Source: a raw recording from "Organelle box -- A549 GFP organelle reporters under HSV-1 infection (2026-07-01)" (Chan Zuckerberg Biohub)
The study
Live A549 human lung adenocarcinoma cells, each well carrying one GFP-tagged organelle marker, were left uninfected or infected with mCherry-tagged herpes simplex virus 1 at MOI 3 and imaged on a spinning-disk confocal every 3 h.

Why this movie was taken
It is one of 9 uninfected control fields (well A1) for the NPM1 marker, to be compared with 16 infected fields (well B1). Nobody selected it for what it shows, and it may be uneventful. Four panels show one field. Top left: GFP-tagged NPM1, a nucleolus marker, as a maximum projection that may not span the full cell depth. Top right: label-free phase, one plane. Bottom left: the virus's mCherry channel, one plane; no virus was added here. Bottom right: Hoechst (DNA), one plane. There are 7 frames, at 0, 3, 6, 9, 12, 15 and 18 h on the infected wells' clock; 0.351 µm per pixel. Contrast is fixed, with gamma 0.7 for fluorescence, and the brightest parts can saturate. Bleaching, drift and focus are uncorrected. Cells can move, divide or detach unseen between frames, and fields of one well may overlap.

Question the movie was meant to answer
Without virus, how do the NPM1 signal, the nuclei and the cells look over 18 h, and what, if anything, changes?

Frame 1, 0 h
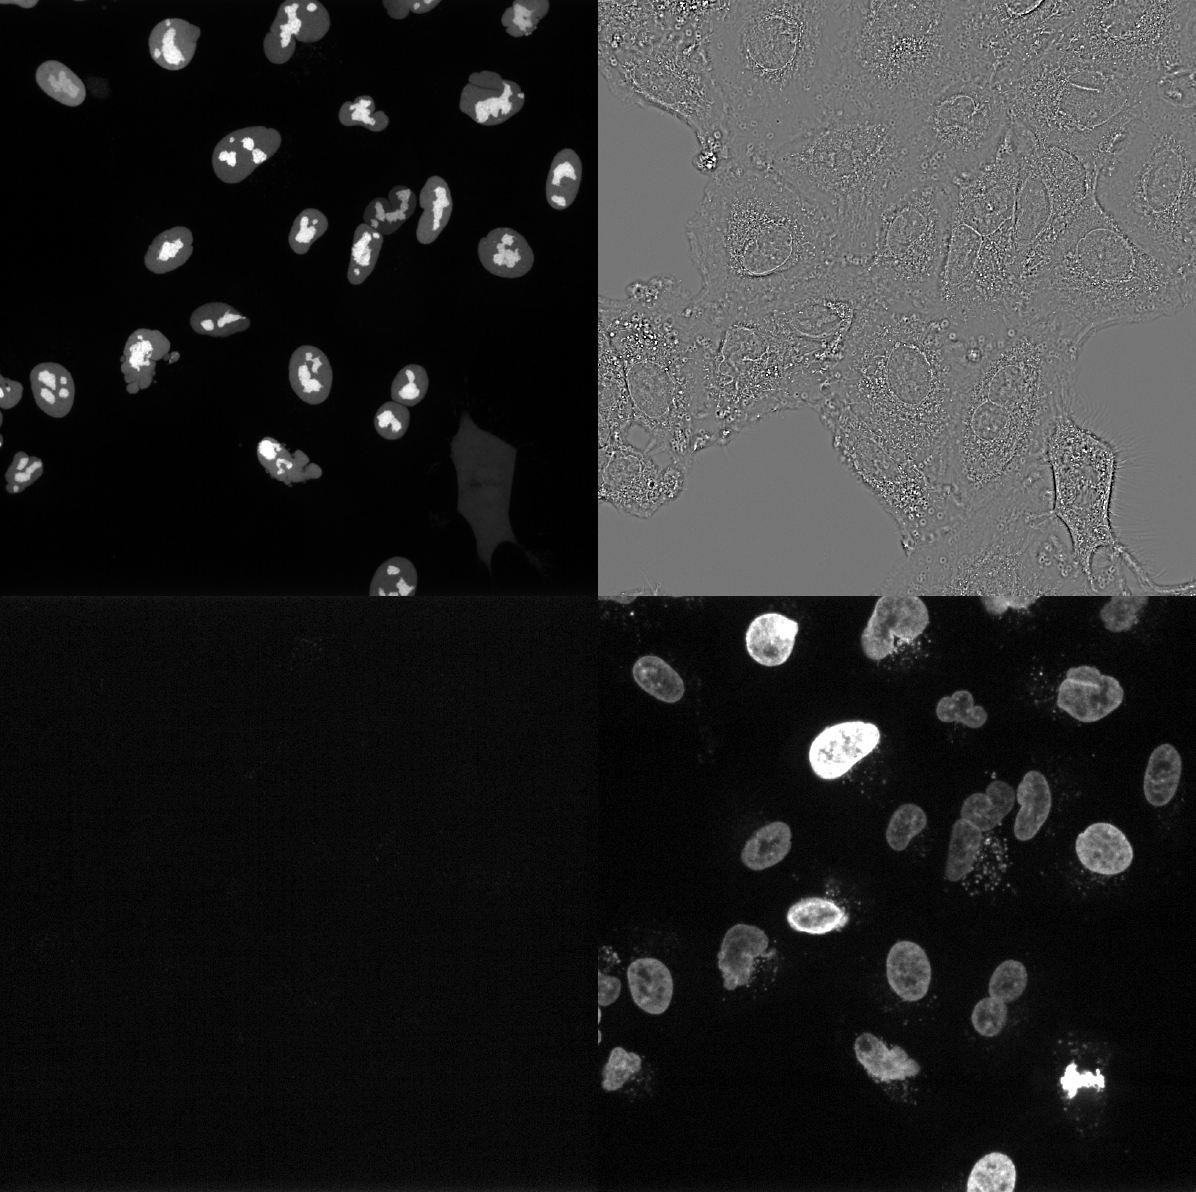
These A549 cells are running ribosome production in their nucleoli, condensates that form around active rDNA. NPM1 is known from other work to scaffold the outer granular component, where pre-ribosomal subunits mature, and to exchange with a nucleoplasmic pool. The infected wells will test whether HSV-1, which replicates in the nucleus, disturbs this arrangement; this well shows what uninfected nuclei do unaided.

Nearly every interphase nucleus holds one to several bright, irregular NPM1 bodies over a dimmer nucleoplasm, while the cytoplasm is almost empty of marker, as expected for working nucleoli. One nucleus near the upper left shows weaker contrast between nucleolus and nucleoplasm. The cells are spread in a patchy sheet with open ground, and the mCherry channel is essentially blank.

One cell at the sheet's lower edge is in mitosis: its chromosomes are condensed into an intensely Hoechst-bright, ragged plate, probably prometaphase or metaphase, and NPM1 fills the whole cell with no nucleoli. Mitotic kinases normally halt rDNA transcription and release NPM1 as the envelope breaks down, so dispersal here is cell-cycle biology, not viral damage.

Several nuclei are lobed or budded, with small NPM1-containing fragments beside one, suggesting faulty earlier divisions or fragile envelopes before any treatment. Hoechst brightness varies widely, probably through dye uptake as well as DNA content and compaction.

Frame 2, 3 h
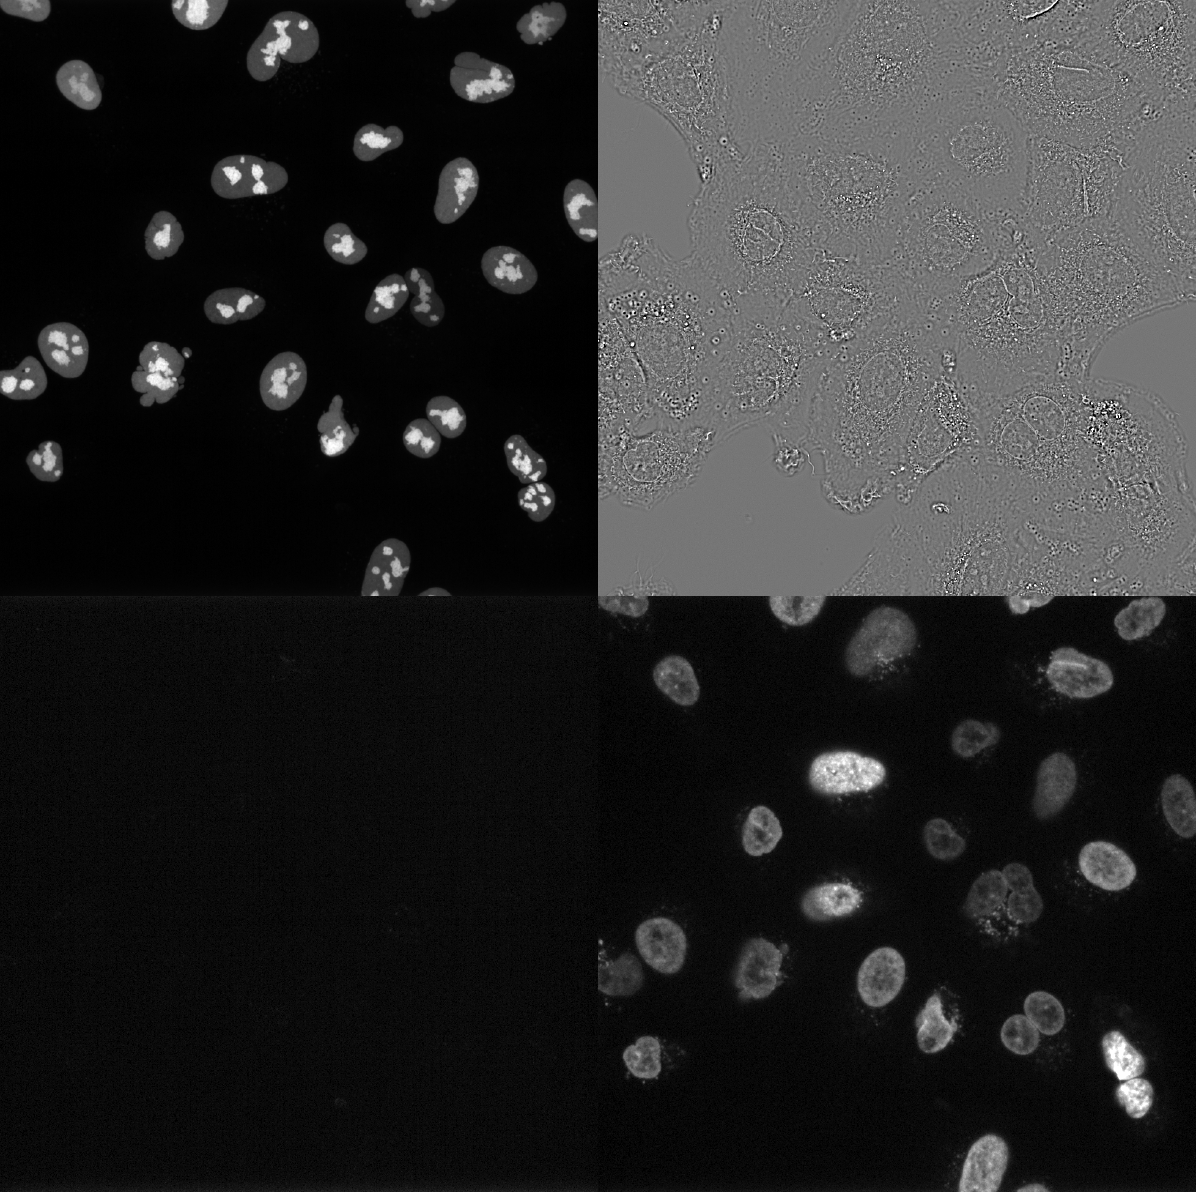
The mitotic cell has finished separating its chromosomes and rebuilt its nucleoli within this 3 h interval. Two adjoining nuclei now lie where its plate was, and NPM1 has left the cytoplasm for several compact bodies in each, over a dim nucleoplasm. This supports reading the earlier dispersal as mitotic. Known from other work, falling Cdk1 activity lets rDNA transcription resume, while NPM1 is re-imported and gathers around the reactivated rDNA; the multiple bodies may later fuse. Both nuclei are still strongly Hoechst-bright, but so is an ordinary interphase nucleus higher in the sheet, so high dye uptake explains this at least as well as incomplete decondensation. They lie so close together that I cannot tell whether cytokinesis was completed.

Elsewhere, interphase nuclei shift and rotate as the cells crawl, but keep their bright nucleoli, including the lobed ones, so misshapen nuclei still maintain this condensate. The nucleus with weak nucleolar contrast looks unchanged. The brightest interphase nuclei have dimmed in Hoechst, which could be bleaching, dye loss or focus rather than DNA loss. mCherry remains essentially blank.

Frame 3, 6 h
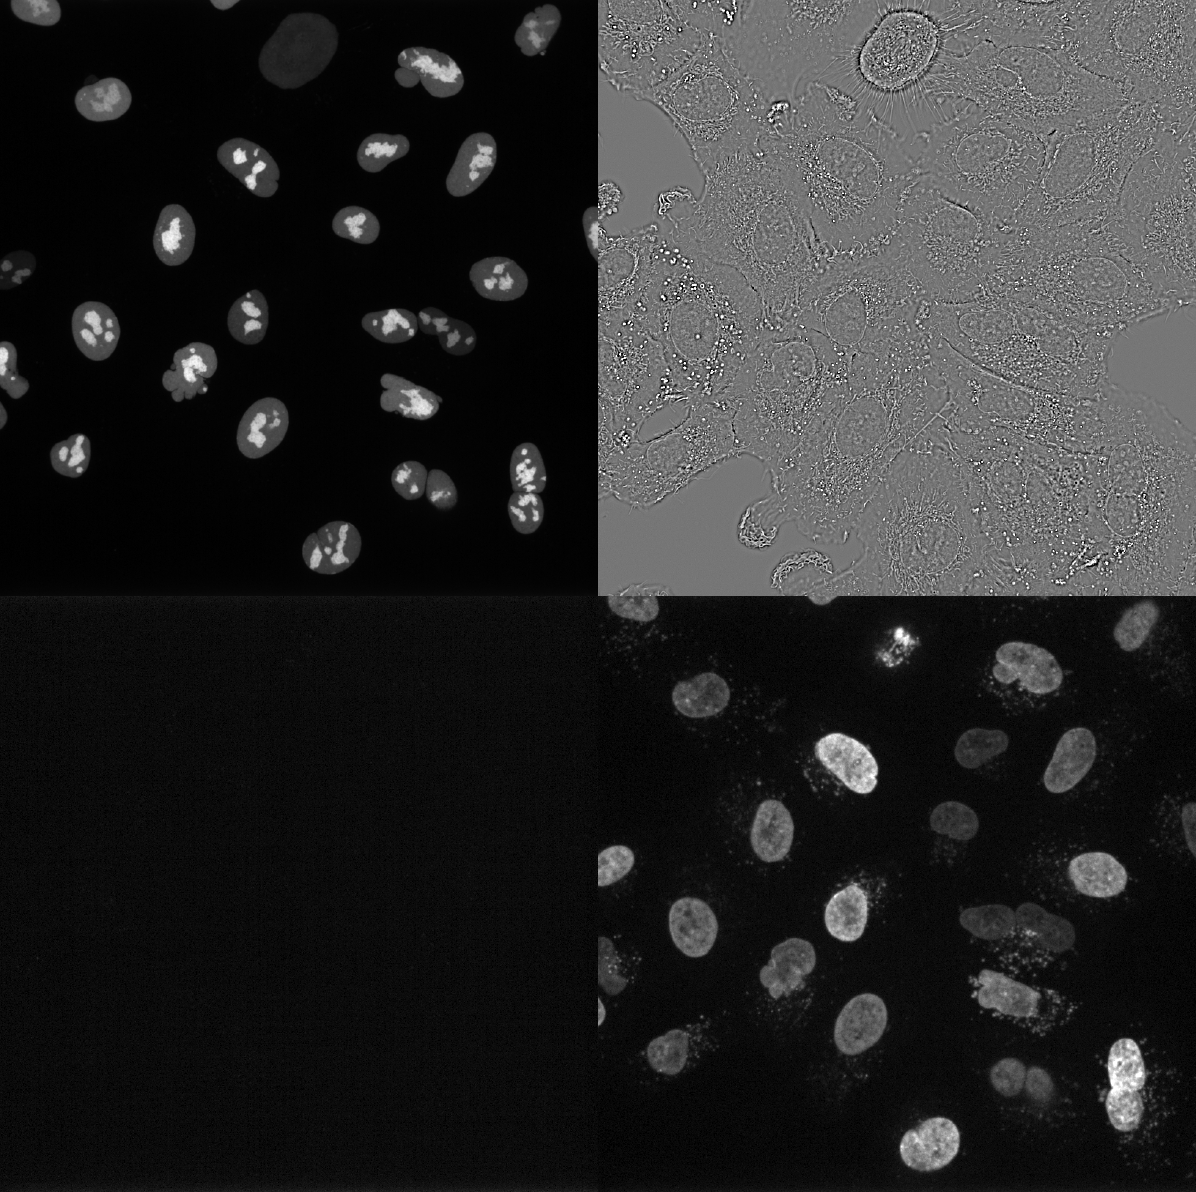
A second cell has entered mitosis and taken its nucleoli apart, so this dispersal recurs without virus. Near the top of the field, probably where the large nucleus with a branching nucleolus sat at 3 h, a cell has rounded up and stays anchored by radiating retraction fibres. NPM1 fills it faintly and evenly, as expected once nuclear protein is diluted through the whole cell. Its Hoechst signal is condensed into irregular clumps rather than a clean plate, suggesting prometaphase or misaligned chromosomes, though one optical plane cannot settle the stage. The fibres and smooth outline argue against apoptosis.

The two post-mitotic nuclei remain pressed together, each still with several NPM1 bodies, so any nucleolar fusion is incomplete after at least 3 h. Interphase cells keep bright nucleoli while moving, and cells have spread over much of the gap at the sheet's lower edge: open ground has shrunk from roughly a fifth of the field at 0 h to under a tenth. Hoechst puncta around nuclei are more evident, perhaps dye accumulating in lysosomes. A weakly NPM1-positive nucleus at the left edge underlines how unevenly cells carry the marker. mCherry stays essentially blank.

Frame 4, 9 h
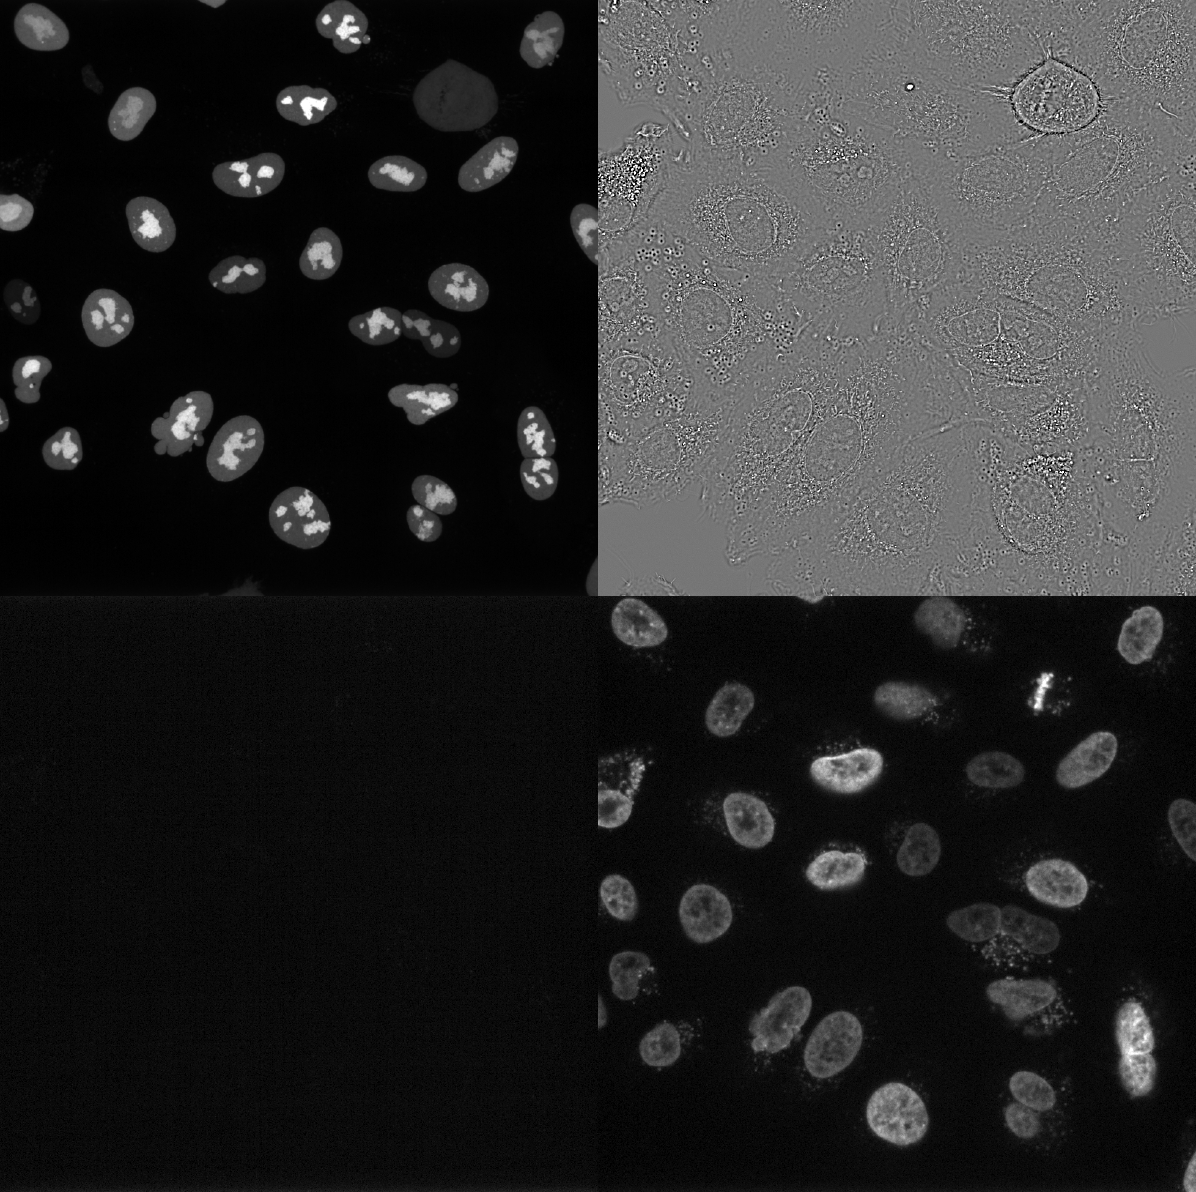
The second mitosis has probably finished, and a third has begun. Two nuclei flank the site of the 6 h mitotic cell, with almost no NPM1 in their cytoplasm and compact nucleoli brighter than their neighbours'. These are most likely its daughters. Their intensity may reflect dense reassembly around reactivated rDNA, or nuclei not yet flattened, which would also explain their soft Hoechst edges. Despite its clumped chromosomes, that cell apparently got through mitosis, although one daughter nucleus is knobbly.

Nearby, the large budded nucleus is gone. A rounded cell with a narrow metaphase plate and diffuse NPM1 sits almost in its place, so a misshapen nucleus apparently did not prevent mitotic entry. Hoechst specks beside the plate could be lysosomal dye or unaligned chromosomes. At the field's lower edge, the tip of another cell shows spiky, diffuse NPM1; it may also be in mitosis, but its chromosomes lie out of view.

The first post-mitotic pair remains pressed together with several nucleoli each. Other interphase nucleoli persist as cells crawl and the open ground shrinks. mCherry stays essentially blank.

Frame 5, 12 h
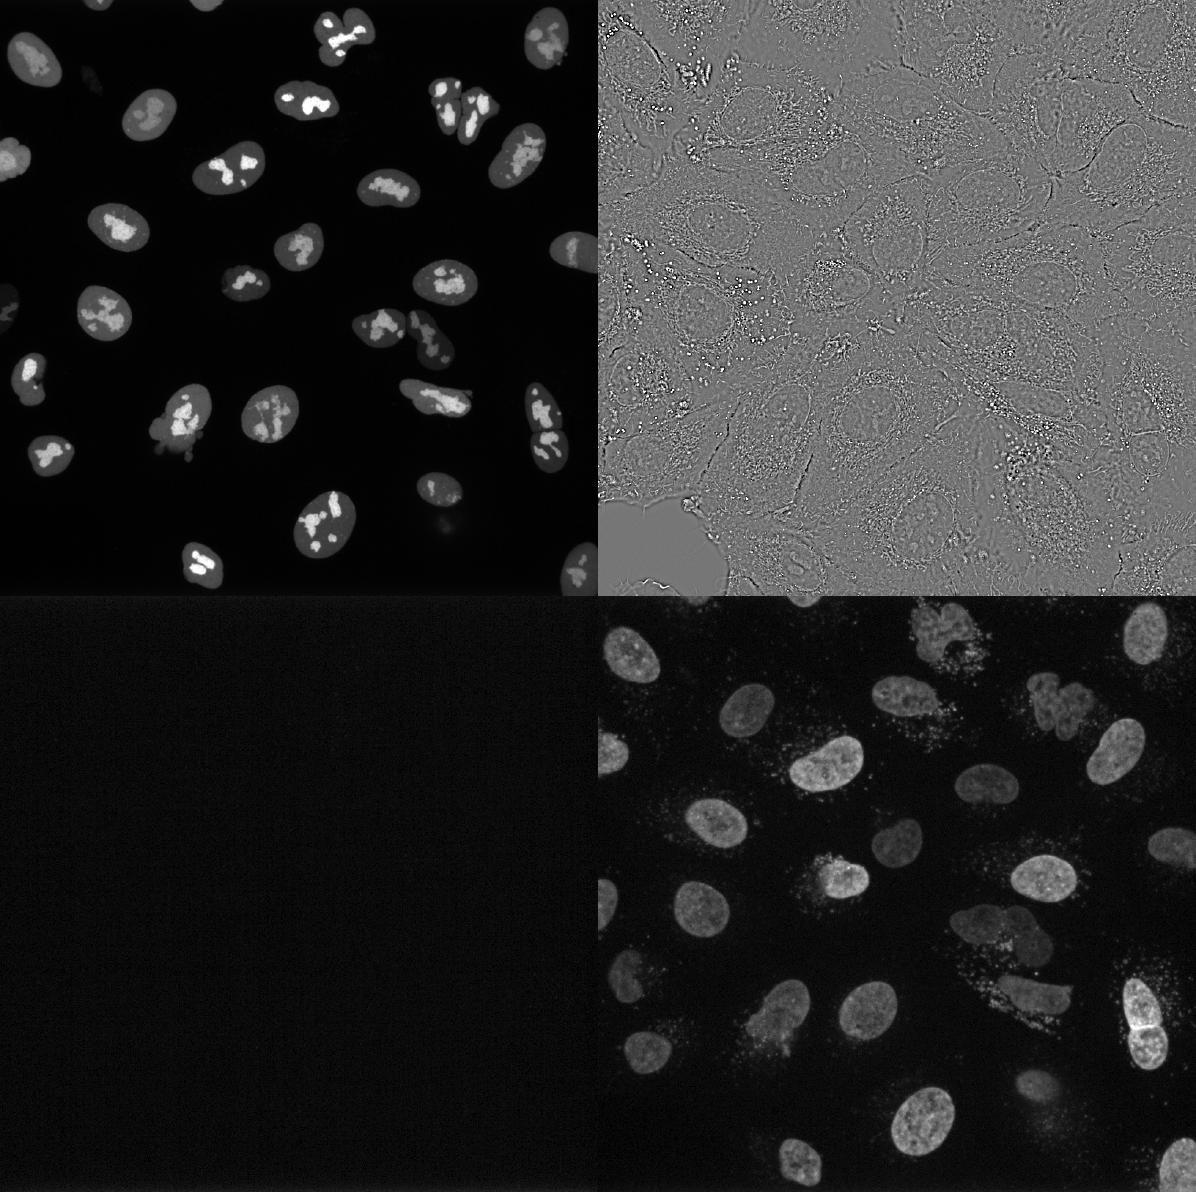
The third mitosis has ended, and nucleoli have reassembled again without virus. Two closely spaced, lobed nuclei occupy the site of the metaphase plate, with bright elongated NPM1 bodies and a cleared cytoplasm. Such lobing may come from lagging chromosomes or uneven envelope reassembly. The knobbly daughter from the second mitosis is now more deeply lobed, yet its NPM1 remains concentrated in nucleoli. Near the lower edge, where diffuse NPM1 showed at 9 h, a compact nucleus with very bright nucleoli has appeared and may be a daughter of that cell.

Some interphase nucleoli are loosening. A central nucleus has NPM1 drawn into thin strands, one at the right edge holds it in a weak strip, and a large nucleus on the left has lost contrast between its branching nucleolus and the nucleoplasm. None has obviously condensed chromatin. This could be early prophase disassembly, or reshaping of the nucleolus within a folded nucleus.

One small paired nucleus leaves only a blurred haze of NPM1 and Hoechst, while its partner has also dimmed. Fading in both channels together is best explained by the cells shifting out of focus; envelope rupture should leave the DNA in place.

The first post-mitotic pair remains abutted. Cells have nearly closed the sheet, and mCherry stays essentially blank.

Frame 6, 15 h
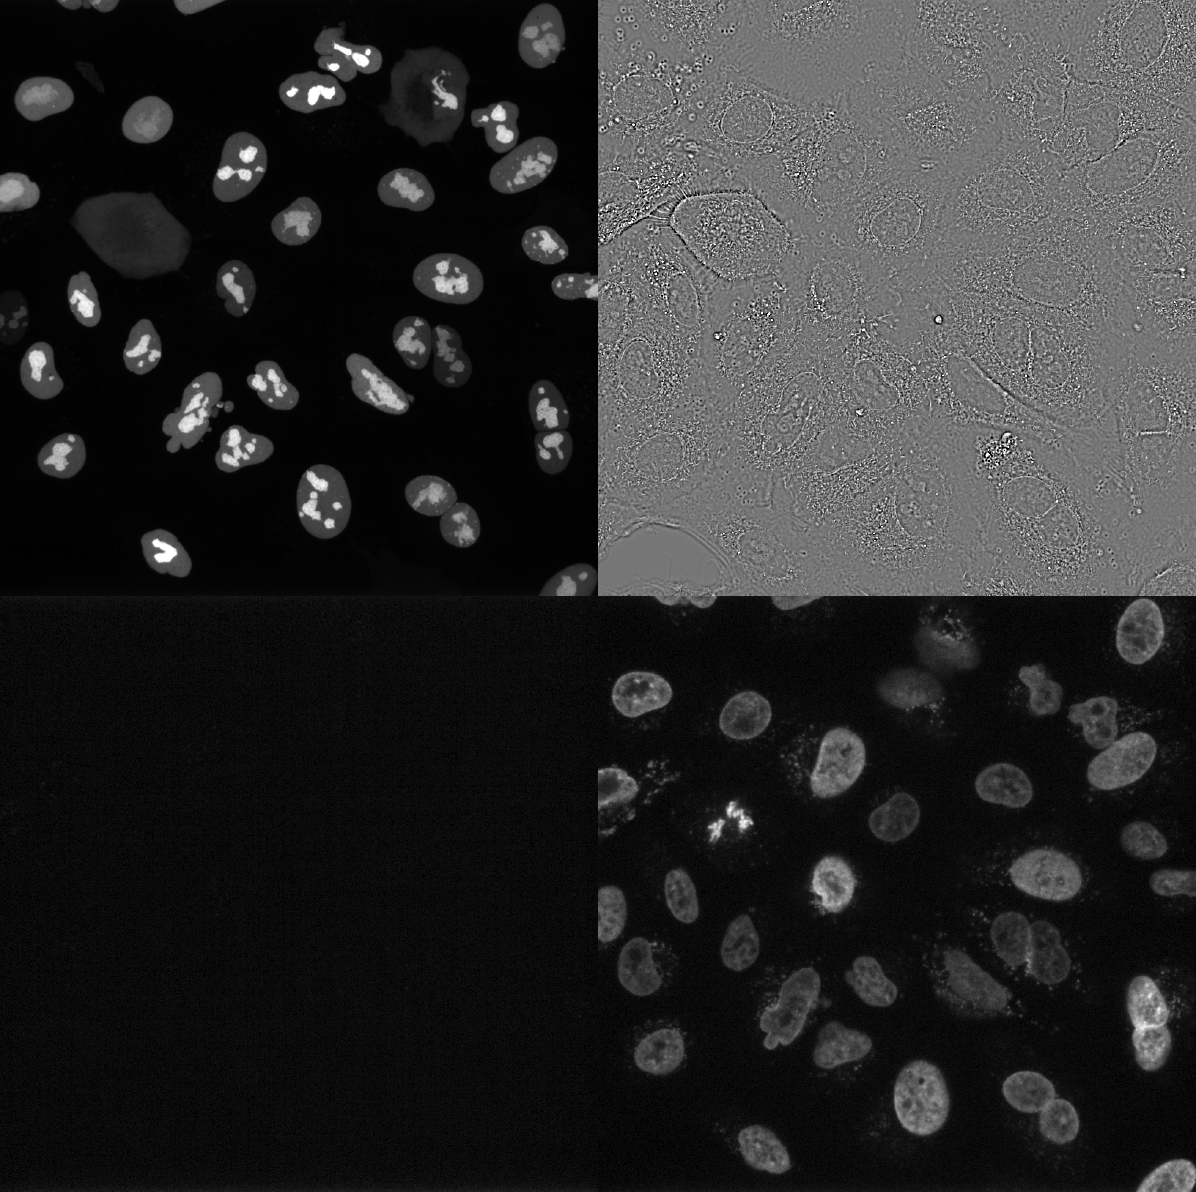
Division has become more frequent without virus: three cells probably completed mitosis unseen in these 3 h, and another is in it. The central nucleus with NPM1 strands has been replaced by two smaller nuclei with compact nucleoli, so that stranding was probably early prophase disassembly. The large nucleus on the left, with its branching nucleolus, and the one at the right edge, with its weak strip, have likewise each given way to a pair. All three had loosened nucleoli at 12 h, so a fall in nucleolar contrast seems to announce division here. Above the left pair, a cell has dispersed NPM1 evenly around clumped, unaligned chromosomes, suggesting prometaphase.

One lobed daughter of the third mitosis now has NPM1 throughout its cytoplasm but keeps bright strands, and its Hoechst is uncondensed. Nucleoplasmic NPM1 has fallen to about the level of the cytoplasm, as expected if the mobile pool has escaped while the nucleolar pool stays bound. Interphase envelope rupture is my best guess, since lobed nuclei have fragile envelopes. Its sister's cytoplasm is clear, so the two no longer share one. Diffuse NPM1 alone therefore need not mean mitosis or infection.

The small paired nucleus that had blurred is sharp again, with nucleoli and DNA. Near the lower edge, separate bright bodies have become one V-shaped nucleolus, consistent with post-mitotic fusion. mCherry stays essentially blank.

